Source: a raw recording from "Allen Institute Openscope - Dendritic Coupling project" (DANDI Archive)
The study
Awake, head-fixed mice, free to run on a wheel, watch Gabor sequences and natural movies whose learned patterns are later violated, while two depths of visual cortex are imaged together. It asks how coupling between apical dendrites and cell bodies relates to predicted and unpredicted input.

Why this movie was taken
It is one recording of many, not chosen for what it shows. Male mouse 661749 (Cux2-CreERT2;Camk2a-tTA;Ai93, 116 days), lateromedial visual area; layer 2/3 pyramidal neurons express GCaMP6f, brighter when calcium rises. Left: nominal 49 µm, aimed at apical dendrites (may include upper somata). Right: nominal 173 µm, aimed at cell bodies. Bright cells can ghost at the same spot in the other panel. 160 frames, 0 to 50.12 s, about 0.3 s each (three raw frames averaged from 9.5 Hz, so fast events are blurred). Motion-corrected and denoised; fixed contrast set separately per panel, gamma 0.7; scale not recorded. Movies: 'flower' reversed then forward 0.8-9.8 s; 'worms' reversed then forward 10.8-19.8 s; 'flower' reversed 20.8-29.8 s; 'Touch of Evil' forward then reversed 30.8-39.8 s; 'worms' forward 40.8-49.8 s; 1 s blanks between. Recorded running speed is 0 throughout.

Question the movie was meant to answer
Does activity at either depth change with the movies or their playback direction, and how do the two depths compare?

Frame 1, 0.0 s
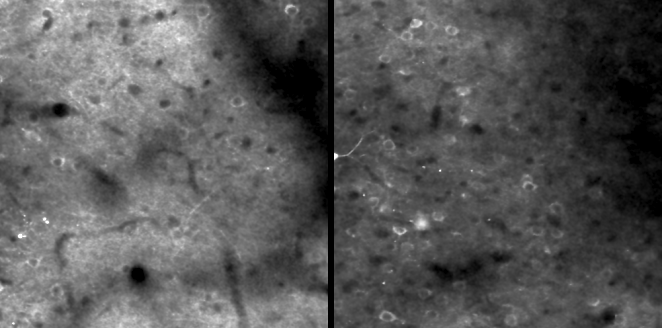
Layer 2/3 pyramidal neurons of the lateromedial area send apical dendrites toward the pia, where their tufts mix with axons. In cortex generally, feedforward input arrives largely near the soma and basal dendrites, while much long-range feedback reaches the tuft. Dendritic calcium can rise through local synaptic input, local spikes or back-propagating action potentials, whereas somatic calcium mainly follows firing. The experiment will show familiar movies forward and reversed to ask whether the two compartments respond alike.

The first movie has not begun, so this frame gives a pre-movie state rather than a response. The shallow plane is mostly fine-grained neuropil, as expected of densely packed labelled processes too thin to resolve singly. Its few ring-shaped cells could be upper layer 2 somata or ghosts from the other plane. The deep plane holds scattered somata whose cytoplasmic GCaMP6f surrounds a dark nucleus, the usual look of healthy expressing cells; two adjoin in the close-up. Unlabelled blood vessels appear dark, and a large surface vessel probably shades the same side of both planes, so dim cells there need not be quiet. One frame cannot separate activity from expression level, and the brightest specks may be calcium-independent autofluorescence.

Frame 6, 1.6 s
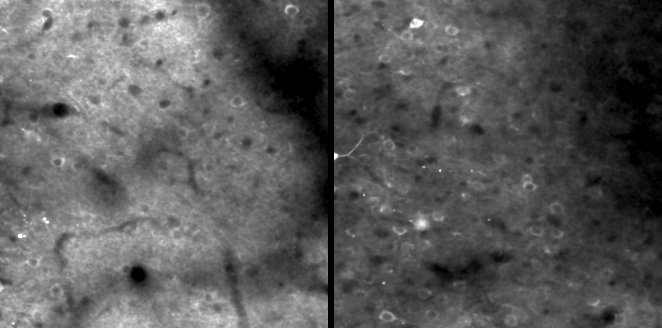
Layer 2/3 activity rises briefly at both depths within a second of reversed 'flower' starting at 0.8 s. The neuropil brightens by roughly 3% in each plane between 0.9 and 1.6 s, and several short shallow processes scattered across the field light up with it. In V1, neuropil pools calcium from many axons and dendrites, and its fluctuations are shared over at least 200 µm (PMC5519560). Many weakly active processes probably rise together here, although light shared between planes may exaggerate the match. Clip onset could drive the rise, but one onset cannot exclude a spontaneous change of state.

Against this background, one deep soma, already fairly bright before the movie and dimmer by 0.9 s, flares at 1.6 s, probably reporting a burst of spikes. The brightest shallow process does not sit at that soma's position, so it is not a simple ghost; it could carry a local dendritic event or a back-propagated spike from another cell. Meanwhile, a thin shallow process and a deep soma that were bright at the start have faded, probably as pre-movie transients decayed. With the mouse still, running cannot explain these events.

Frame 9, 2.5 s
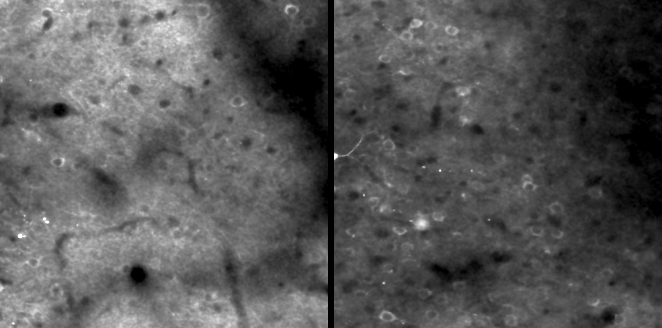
The brief rise of 1.6 s is now ending at both depths, with no comparable event replacing it. The neuropil has returned to about its earlier level by 2.5 s and the scattered shallow spots have faded, so the wider activation lasts only about a second and reversed 'flower' does not sustain it. The flaring deep soma stays bright at 1.9 s, dims by 2.2 s and by 2.5 s again shows a cytoplasmic ring around a dark nucleus. The spikes that drove it have probably stopped or become sparse, letting pumps and exchangers clear calcium while GCaMP6f releases what it had bound.

The brightest short shallow process follows nearly the same course: bright through 1.9 s, weaker at 2.2 s and almost lost in the neuropil at 2.5 s. Because many other processes and the neuropil share this timing, it does not make the process and the soma one cell; a common drive explains it as well. By contrast, the bright cell and long process at the edge of the deep plane hold steady, suggesting strong expression or persistently high calcium rather than a transient.

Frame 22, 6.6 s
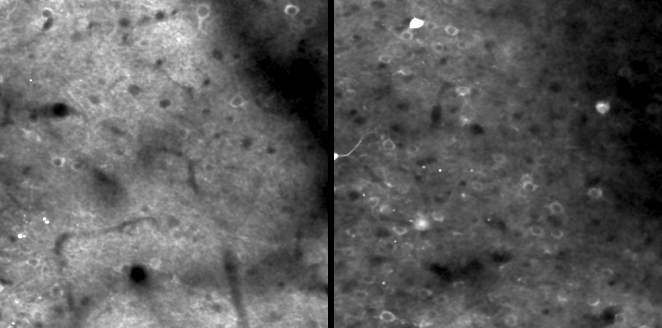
A small ensemble of deep pyramidal neurons becomes active within a broader rise at both depths. The long-active soma that flared at 1.6 s dims to a faint ring by 4.4 s, jumps in brightness at 4.7 to 5.0 s, dips, then saturates the display by 6.0 s. A response held for over a second suggests repeated spiking. Two other deep somata brighten with its first peak at 5.0 s. At 6.3 s a diffuse deep patch and a small soma, both on the side away from the large surface vessel, peak together, and a neuron in the vessel-shaded region stands out at 6.6 s, confirming that a dim cell there need not lack indicator.

The neuropil climbs by about 3 to 4% in both planes between 5.4 and 6.6 s, first on the side of the field where the patch lies. Individual onsets are staggered, but this shared climb leaves room for a common visual or state-related drive. If the two directions share the time equally, the switch falls near 5.3 s, after the first neuron's renewed rise had already begun; one pass cannot separate direction from content. The shallow plane shows only a faint ghost of the strongest soma and no comparable flare.

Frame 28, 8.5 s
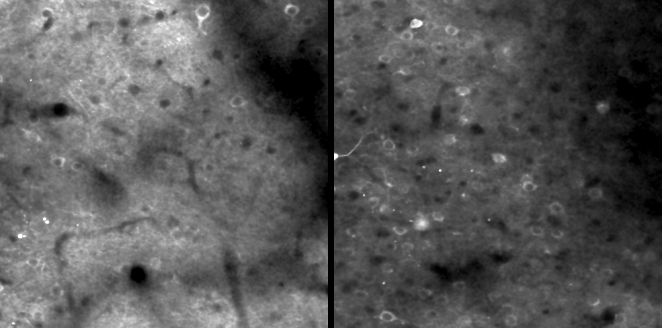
The broad rise passes its peak and subsides while activity moves through a sparse set of layer 2/3 cells. Neuropil signal is highest at both depths from 6.6 to 7.3 s, with the strongest brightening now on the side beside the large surface vessel, as if a wave of activation had crossed the field. LM is retinotopic, so a moving scene feature could do this, but so could an internal wave. By 8.5 s the neuropil has fallen slightly below its usual level.

The first deep neuron stays saturated until about 7.9 s, then dims. The vessel-shaded cell peaks near 7.3 s and has mostly faded by 8.5 s, its calcium probably clearing as spiking subsides. Another deep soma peaks at 7.3 s and is largely dim by 7.9 s. At 8.2 s a further deep soma lights up, together with a diffuse deep patch that began brightening at 7.9 s. A shallow ring-shaped cell beside the large vessel, weakly brighter near 7 s, rises with its attached process at 7.9 s, peaks at 8.2 s and fades by 8.5 s. No deep cell flares at its position, so it is probably a real upper layer 2 neuron rather than a ghost.

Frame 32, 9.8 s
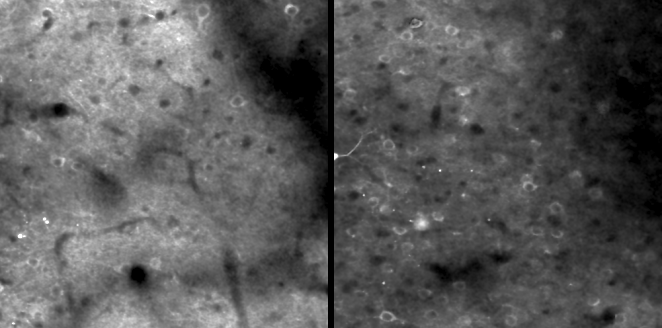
Layer 2/3 activity keeps passing between individual neurons as 'flower' reaches its end. The deep soma that lit up at 8.2 s loses most of its signal by 8.8 s and is a faint ring by 9.1 s, so its firing was probably brief. A different deep soma brightens more slowly, peaks at 9.1 s and then dims. The long-active soma near the top edge settles to a ring and the vessel-shaded cell loses its residual signal, consistent with calcium clearing as spiking subsides.

At 9.5 s two more deep cells brighten weakly, one already dimmer at 9.8 s, and at 9.8 s another soma lights up nearer the top of the vessel-shaded side. A short shallow process peaks in that same frame. It lies well away from this soma, so it is not its ghost; they could be a cell and its dendrite, or two cells sharing drive. The neuropil rises by about 2% at both depths between 9.1 and 9.8 s, which makes a shared drive the safer reading. These late events could reflect the final scenes or spontaneous activity; those starting at 9.5 s precede the nominal 9.8 s offset, so its blank cannot explain them.

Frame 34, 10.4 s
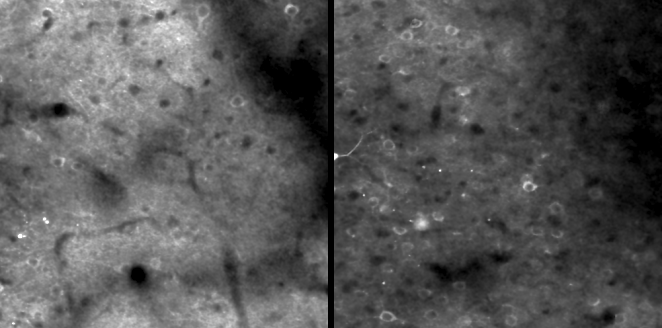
One layer 2/3 neuron fires during the blank after 'flower', while the cells active at the clip's end fall quiet. The lower soma of a touching deep pair, a plain ring at 9.8 s, flares at 10.1 s together with a short spur on one side, probably its proximal dendrite, and is dimmer by 10.4 s. That course suggests a brief burst followed by calcium clearance. Its neighbour barely changes, so even adjoining cells are recruited separately. A short deep process nearby also brightens at 10.1 s and persists, but has no visible link to the soma.

The soma that lit up near the top of the shaded side at 9.8 s is almost gone by 10.4 s, and the shallow process that peaked with it fades too. The flare's timing allows an offset response, but a delayed response to the last scenes or spontaneous firing fits equally well. The neuropil sinks by about 1.5% at both depths over the same interval. Withdrawal of the visual drive could explain this, but swings of that size also occur within clips, so it is not evidence of an offset response.

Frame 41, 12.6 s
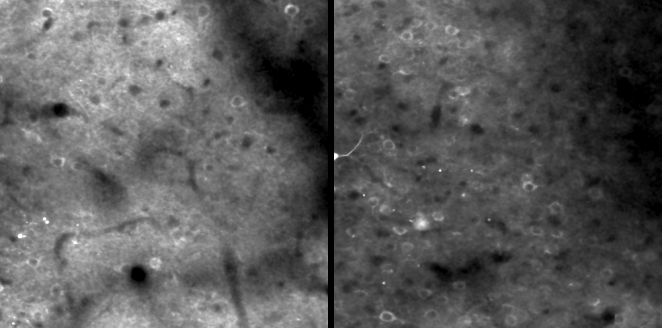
Separate shallow processes, then an upper layer 2 neuron, become active as reversed 'worms' begins, while few deep somata change. The first clear event is a shallow process that brightens at 11.3 s, about half a second after the 10.8 s onset, peaks near 11.7 s and then slowly fades. No deep cell flares at its position. A response to clip onset is possible, but one event at 0.3 s sampling cannot show it. The upper layer 2 neuron next to the round dark vessel gains calcium more gradually and stands out from 12.0 to 12.6 s, which suggests repeated modest spiking.

The deep soma that flared in the blank has settled by 10.7 s to a ring matching its neighbour, supporting a brief burst that ended before 'worms' could act. The nearby deep process fades too.

At 12.6 s two other short shallow processes begin to light up, well away from the rising cell, with no visible link to it. The neuropil rises by about 1 to 2% at both depths, but only from about 12 s, more than a second after onset. The new movie therefore produces no sharp tuft-wide response at its start.

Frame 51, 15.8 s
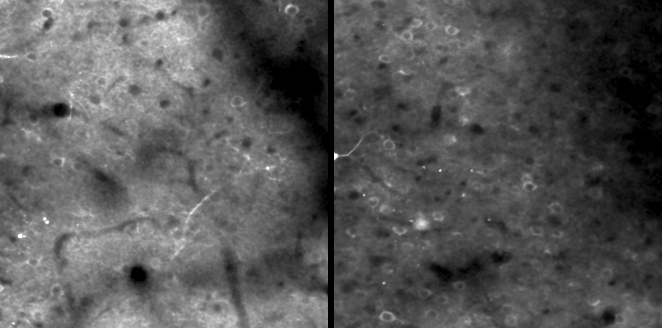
A long stretch of shallow dendrite and a cluster of finer branches beyond it raise their calcium, the clearest apical-layer event so far. The fine branches start near 14.5 s and peak at 15.8 s; the stretch follows from about 14.8 s and is brightest at 15.4 to 15.8 s, with no matching deep signal, so a ghost is unlikely. The same stretch and the brightest spot of the cluster were also lit together at 0.0 s and not otherwise so far, which supports one tuft although no continuous link is visible. Timing alone would not: another shallow process on the far side of the field follows nearly the same course. Repeated back-propagating spikes or a dendritic spike could fill so much dendrite; back-propagated spikes evoke little calcium in some layer 2/3 branches (PMC8979587), so patchy filling does not decide between them.

Several other shallow processes light up from 13.8 s while the neuropil is raised by about 2 to 3% at both depths, so wider drive may contribute. A deep soma also flares, from 14.5 s, and decays to a faint glow by 15.8 s while the branches climb. These events begin before 15.3 s, so a midpoint reversal would not have triggered them.

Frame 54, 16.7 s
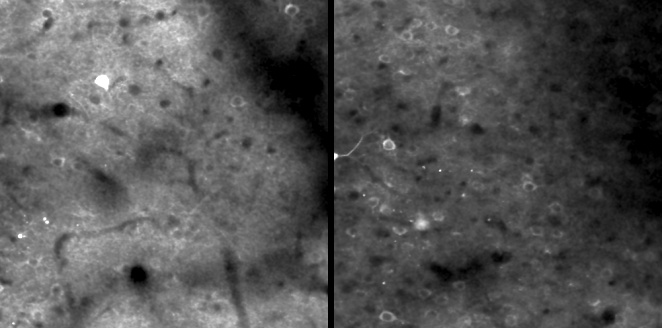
An upper layer 2 neuron fires strongly while activity around it ebbs at both depths. Its shallow soma is still a ring around a dark nucleus at 16.4 s, already brighter than before, then saturates the display at 16.7 s, probably reporting a high-frequency burst. That earlier ring suggests its filled look is display saturation rather than indicator leaking into the nucleus. No deep cell flares at its position, so it is probably not a ghost.

A deep soma near the long edge process also brightens at 16.4 s but is already dimmer at 16.7 s, as after a brief burst. If the clip reversed at its midpoint, near 15.3 s, both rises come about a second later and forward content could drive them; the switch time is not recorded, and spontaneous firing is not excluded.

The long shallow dendrite and finer branches fade together from 16.1 s, leaving only a faint trace by 16.7 s, consistent with calcium being cleared from one tuft. The dendrite's decline before the shallow soma's flare argues against that burst causing its signal. The neuropil falls by about 2% in each plane over the same second, so many processes probably quiet together while this one neuron bursts.

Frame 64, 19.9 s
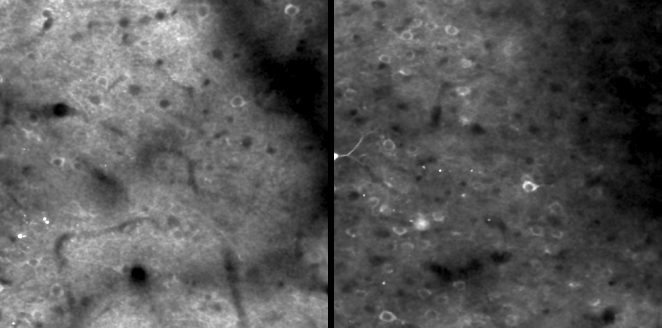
The upper layer 2 neuron ends its burst and returns to rest within about 2 s, while a deep neuron fires just before 'worms' closes. The shallow soma is still near saturation at 17.3 s, but a dark nucleus reappears inside it. It is a clear ring at 17.7 s and a faint one from 18.3 s, consistent with spiking stopping and calcium being cleared. The deep soma near the edge process is dim by 17.0 s, so neither cell responds throughout the rest of the passage. Another deep soma lights up only briefly, near 17.7 s.

The neuropil reaches its lowest level at both depths near 17 s, just as the shallow neuron is brightest, and recovers only by 19.9 s. A single cell can therefore fire strongly while most surrounding processes are quiet. At 18.3 s, a few tiny spots light up in the shallow neuropil and largely fade by 18.9 s, perhaps boutons, spines or dendrites crossing the plane.

The lower cell of the touching pair flares at 19.5 s with a short process, probably a proximal dendrite, and is already dimmer by 19.9 s. Its peak precedes the 19.8 s offset, so the blank did not trigger it; late scenes or spontaneous firing remain possible.

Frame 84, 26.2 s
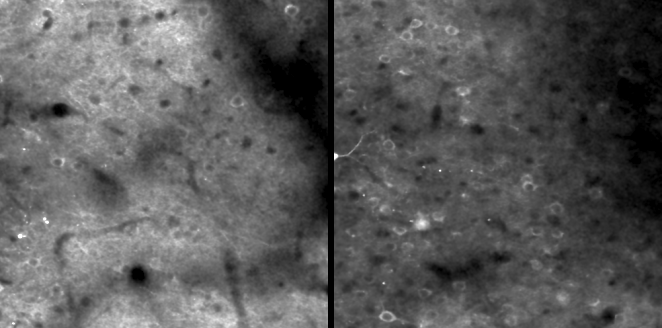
The layer 2/3 population is quiet as reversed 'flower' returns, then isolated neurons fire in turn. The lower cell of the touching pair is already much dimmer at 20.8 s and a modest ring by 22.1 s, as expected when spiking stops and calcium is cleared. Its bursts at 10.1 s and 19.5 s fall just after one movie's end and just before another's, so they do not share one trigger. Its neighbour again stays level.

The early rise seen about a second after the first onset of reversed 'flower' does not recur: neuropil stays level or slightly lower through the first seconds at both depths. The strongest event comes at 24.9 s, when a deep ring-shaped soma low in the field nearly saturates, then dims over about a second, probably after a brief burst.

At 26.2 s a diffuse deep patch and a small soma brighten together. Both sit where a patch and a small soma brightened together at 6.3 s. Each pairing follows its 'flower' onset by about 5.5 s, which hints that the same scene or the same moment of the clip recruits them again. Two occasions could still be coincidence, and the shallow dendrites show no comparable flare.

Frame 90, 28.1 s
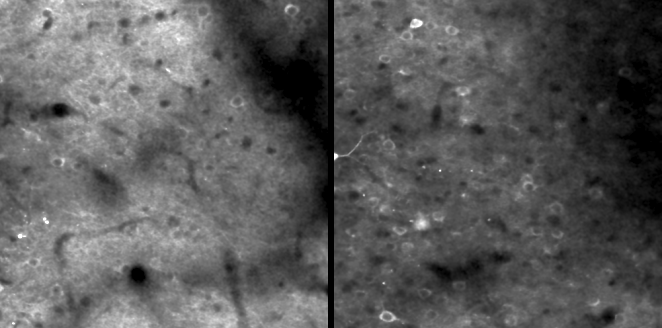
Deep layer 2/3 neurons that were active together in the first 'flower' block fire again at nearly the same delay in this one. The long-active soma near the top edge is a ring at 26.5 s, saturates the display by 26.8 s and is only starting to dim by 28.1 s. The vessel-shaded neuron rises from 26.2 s, peaks at 26.8 s and has nearly faded by 28.1 s. The diffuse patch and small soma brighten at 26.2 to 26.5 s and are weak by 27.1 s. All four were active between 6.0 and 7.3 s, about 5 to 6.5 s after 'flower' onset, as here.

This is the movie's best sign of a stimulus-locked response. If the first clip had switched to forward near 5.3 s, the scenes at this delay would differ; the match suggests either that it was still playing in reverse or that direction matters little to these cells. Two presentations cannot decide, and chance remains possible.

Deep neuropil also rises by about 3% near 27.7 to 28.1 s, with a smaller shallow rise. A short shallow process brightens at 28.1 s, more than a second after the top-edge neuron's flare and away from it, so it is unlikely to be its ghost or an immediate back-propagated signal.

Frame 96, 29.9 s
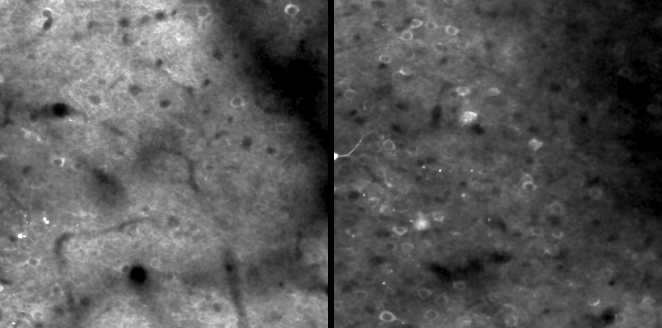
Activity passes to two other deep layer 2/3 neurons as reversed 'flower' ends. The first is almost invisible at 29.0 s, flares at 29.3 s and is dimmer by 29.9 s, which suggests a brief burst. A weaker brightening occurred at its position at 9.5 to 9.8 s, also within the last half-second of a 'flower' block, so it may be another cell recruited at the same point of the clip. The second, a weak patch beside a dark vessel, flares at 29.6 s and stays bright. Both rises precede the 29.8 s offset, so late scenes or spontaneous firing could drive them, but the blank cannot.

The neuron near the top edge brightens slightly again up to 29.0 s before settling to a ring, so further spikes probably prolonged its response.

The short shallow process peaks at 29.3 s, holds some of its calcium at 29.6 s and is nearly lost at 29.9 s. It began more than a second before either new soma, and therefore probably belongs to another cell. The touching pair stays level, and the neuropil shows no comparable rise.

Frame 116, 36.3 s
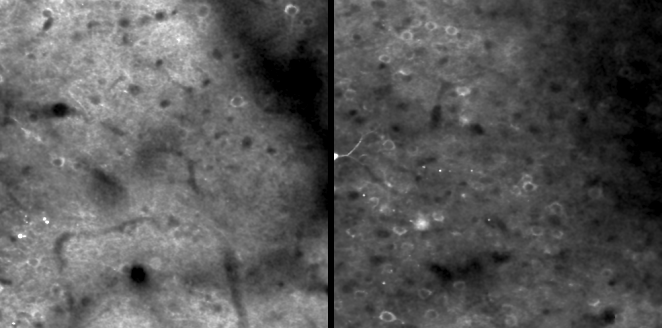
The deep layer 2/3 neurons active at the end of 'flower' return toward baseline, and 'Touch of Evil' recruits cells singly or in small coincidences. By 30.9 s the bright cell beside the dark vessel has fallen close to its earlier weak patch and the other late-firing cell has nearly vanished, consistent with spiking stopping and calcium being cleared. The touching pair stays level through the blank, so this movie's end recruits neither member.

At 31.5 s, about 0.7 s after onset, a deep soma in the vessel-shaded region and a short shallow process peak in the same frame, far enough apart that neither is a ghost of the other. Their timing permits a response to the clip's start, but not a link between them. A deep soma low in the field peaks at 32.8 s and is dim by 34.0 s. A barely visible neuron beside the touching pair flares at 33.7 s and is gone by 35.3 s while the pair hardly changes, again showing separate recruitment of close neighbours. These events precede the midpoint near 35.3 s, so a switch there could not have caused them.

The neuropil varies by only about 1% at both depths, with no clear response to the new movie.

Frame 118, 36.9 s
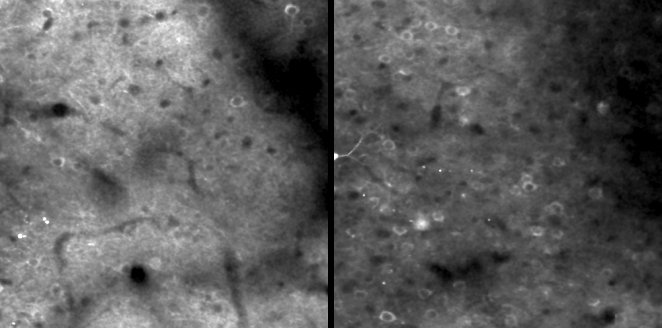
Layer 2/3 activity rises together across both planes, with several neurons standing out of the shared increase at 36.9 s. The neuropil climbs by about 2.5% in the shallow plane and 4% in the deep plane between 36.3 and 36.9 s, the steepest deep rise so far, so many axons and dendrites probably become active at once. The strongest single cell is a deep soma in the vessel-shaded region, almost invisible through 36.6 s and then bright within one frame, so it probably fired a short burst. It sits where the vessel-shaded neuron fired in both 'flower' blocks, so it is not tied to that movie. A small deep cell above the touching pair and another soma below the pair brighten more weakly in the same frame, while the pair itself barely changes.

A short shallow process also lights up, with no deep cell flaring at its position, so it is probably not a ghost; nothing links it to these somata. The shared onset favours common drive. It comes over a second after the clip's midpoint and could follow a scene feature or a spontaneous change of state, which one pass cannot separate. Running cannot explain it, because the mouse is still.

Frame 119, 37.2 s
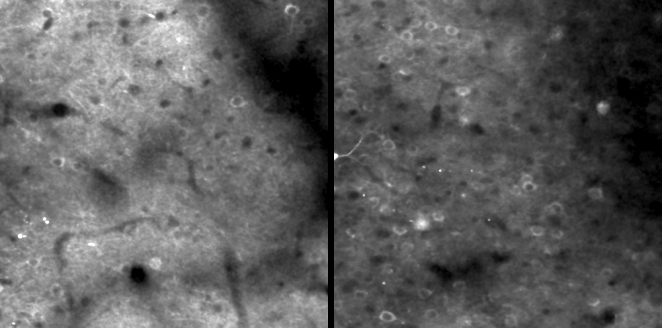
The shared rise holds at its peak while its most active members change. The neuropil stays high in both planes at 37.2 s, so common drive persists even though single cells come and go. The vessel-shaded deep soma brightens further, so its spiking probably continued, although a burst late in the previous averaged frame could look similar. The small deep cell above the touching pair has already faded into the background, which suggests only a spike or two. A second shaded soma, almost invisible before, now appears nearer the top.

In the shallow plane, the upper layer 2 cell beside the round vessel brightens, with no matching deep flare. It is probably the neuron that rose during reversed 'worms', so it may not be selective for that movie. A short process near the top also peaks in this frame. This process and the second shaded soma peaked together once before, at 9.8 s, and they lie too far apart to be ghosts. They are therefore the best candidate here for a soma and its own dendrite. However, both coincidences fell during rises in neuropil, so two cells sharing drive could give the same timing.

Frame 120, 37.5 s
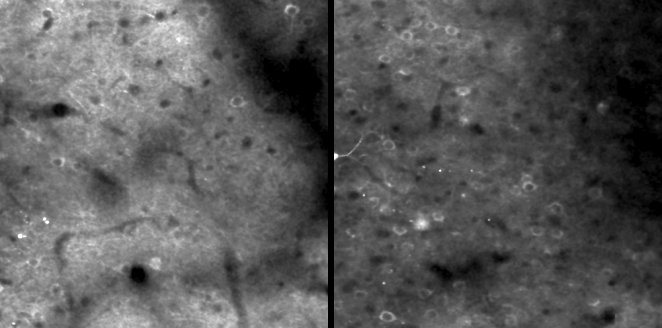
The shared activation ends abruptly, and most of its members fall quiet together. The neuropil loses about 2% in the shallow plane and 4% in the deep plane between 37.2 and 37.5 s. In the same step, the vessel-shaded soma loses most of its signal, while the second shaded soma nearer the top and a weaker one below the touching pair fade toward background. The pair itself dims slightly with the neuropil. Structures keep their shape and position, so a shift in focus is unlikely; a loss of common drive fits better. Such a fast fall in the cells suits GCaMP6f after a brief burst: spiking stops or becomes sparse, and calcium is cleared before the next averaged frame.

In the shallow plane, a short bright process near the lower vessel almost vanishes over the same interval, and a few tiny spots that had appeared at 37.2 s in the upper neuropil fade. The upper layer 2 cell beside the round vessel keeps most of its raised calcium, so it probably spikes longer or started later. The clip is still playing, so its end did not cause this quieting; a passing scene feature or a change of internal state remains possible.

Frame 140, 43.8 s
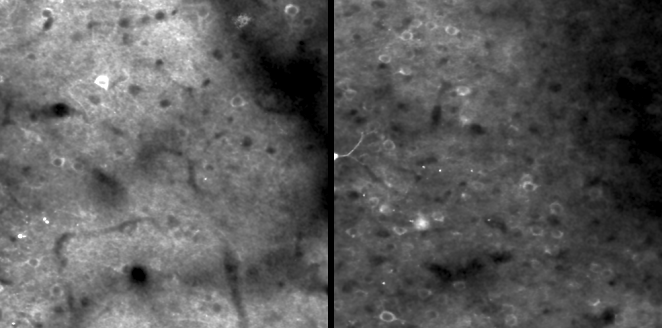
An upper layer 2 neuron now fires strongly about 3 s into forward 'worms'. Its shallow soma is a faint ring at 42.9 s, brightens from 43.2 s and saturates the display by 43.8 s, probably reporting a strong burst; no deep cell flares there. It matches in position and shape the neuron that saturated at 16.7 s, so both strong bursts came during 'worms', though two events prove no preference. A speckled cluster beside the large surface vessel also lights up, from 43.5 s, perhaps one cell's fine branches; nothing links it to the soma.

Earlier, a deep soma near the top edge, distinct from the 'flower' neuron beside it, saturates at 39.1 s and fades over about a second, so it fired late in 'Touch of Evil'. A neuron beside the touching pair is bright at 39.7 s and gone by 40.7 s; it is probably the cell that flared at 33.7 s. The pair's lower member flares at 41.6 to 41.9 s, after 'worms' begins, and is dim by 42.9 s, so its bursts follow no single movie boundary. The upper layer 2 cell beside the round vessel had faded by 38.5 s. Neuropil rises gently, by about 2 to 3% at both depths, from 40.7 to 43.8 s.

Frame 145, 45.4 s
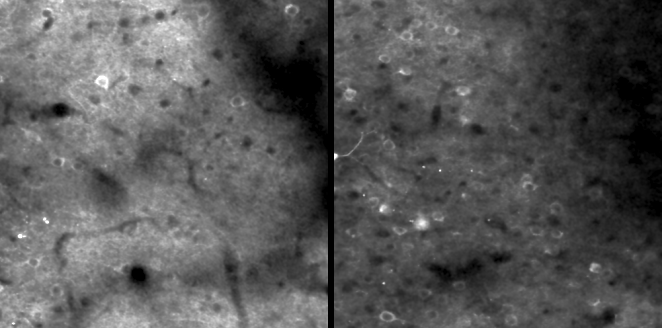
The upper layer 2 neuron keeps its calcium high for about another second, making this a sustained response. Its shallow soma stays near saturation from 44.1 to 45.1 s, hiding the nucleus at its peak, and is a clear ring again by 45.4 s, so spiking has probably slowed and clearance now dominates. If 'worms' switched to forward at its midpoint, near 15.3 s, this burst started over a second later in the forward passage than the one at 16.7 s, which argues against locking to one scene. That switch time is assumed, however.

The neuropil rises to a brief peak at both depths at 44.1 s, when fine spots light up across the shallow plane, and it has returned to its usual level by 44.8 s. Many processes probably share a short activation that the bright neuron outlasts. The speckled cluster fades from 44.1 s and is nearly gone by 44.8 s while that soma is at its peak, so it probably belongs to another cell.

In the deep plane, one soma in the lower field flares at 44.8 s and is still bright at 45.4 s. A second, on the side of the long edge process, joins by 45.1 s. Their onsets follow the shared peak and suggest separate recruitment.

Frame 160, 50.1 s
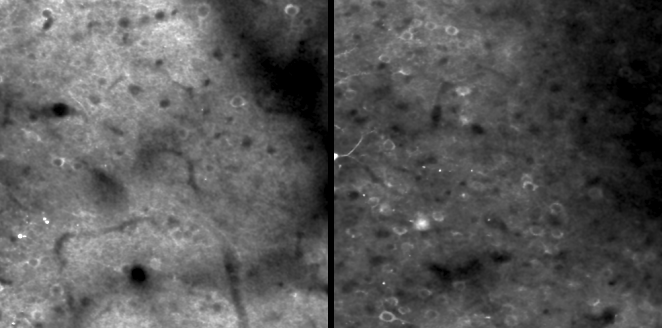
Layer 2/3 activity passes through a last series of neurons and then settles as forward 'worms' ends. The upper layer 2 neuron dims to a ring by 46.0 s and is barely visible by 47.0 s, so its spiking has probably stopped and calcium is being cleared. The deep somata bright at 45.4 s have also dimmed by 46.0 s. Three deep somata toward the top edge then brighten one after another between 46.0 and 46.7 s, with a small rise in deep neuropil, and mostly fade by 47.3 s. None sits at the position of the top-edge neuron active during 'flower', which stays at rest. Another deep cell brightens near 48.9 s.

A small soma low in the field rises from 49.5 s, peaks at 49.8 s and is already dimmer at 50.1 s. Its rise begins before the 49.8 s offset, so the blank did not start it. Thin deep processes are also clearer at 50.1 s, with no visible parent cell.

Across this recording, sparse somatic firing rides on small neuropil swings shared by both depths. An ensemble recurs at a similar delay in both 'flower' blocks, but two presentations cannot separate movie, direction and chance, and no dendrite is traced to its soma.

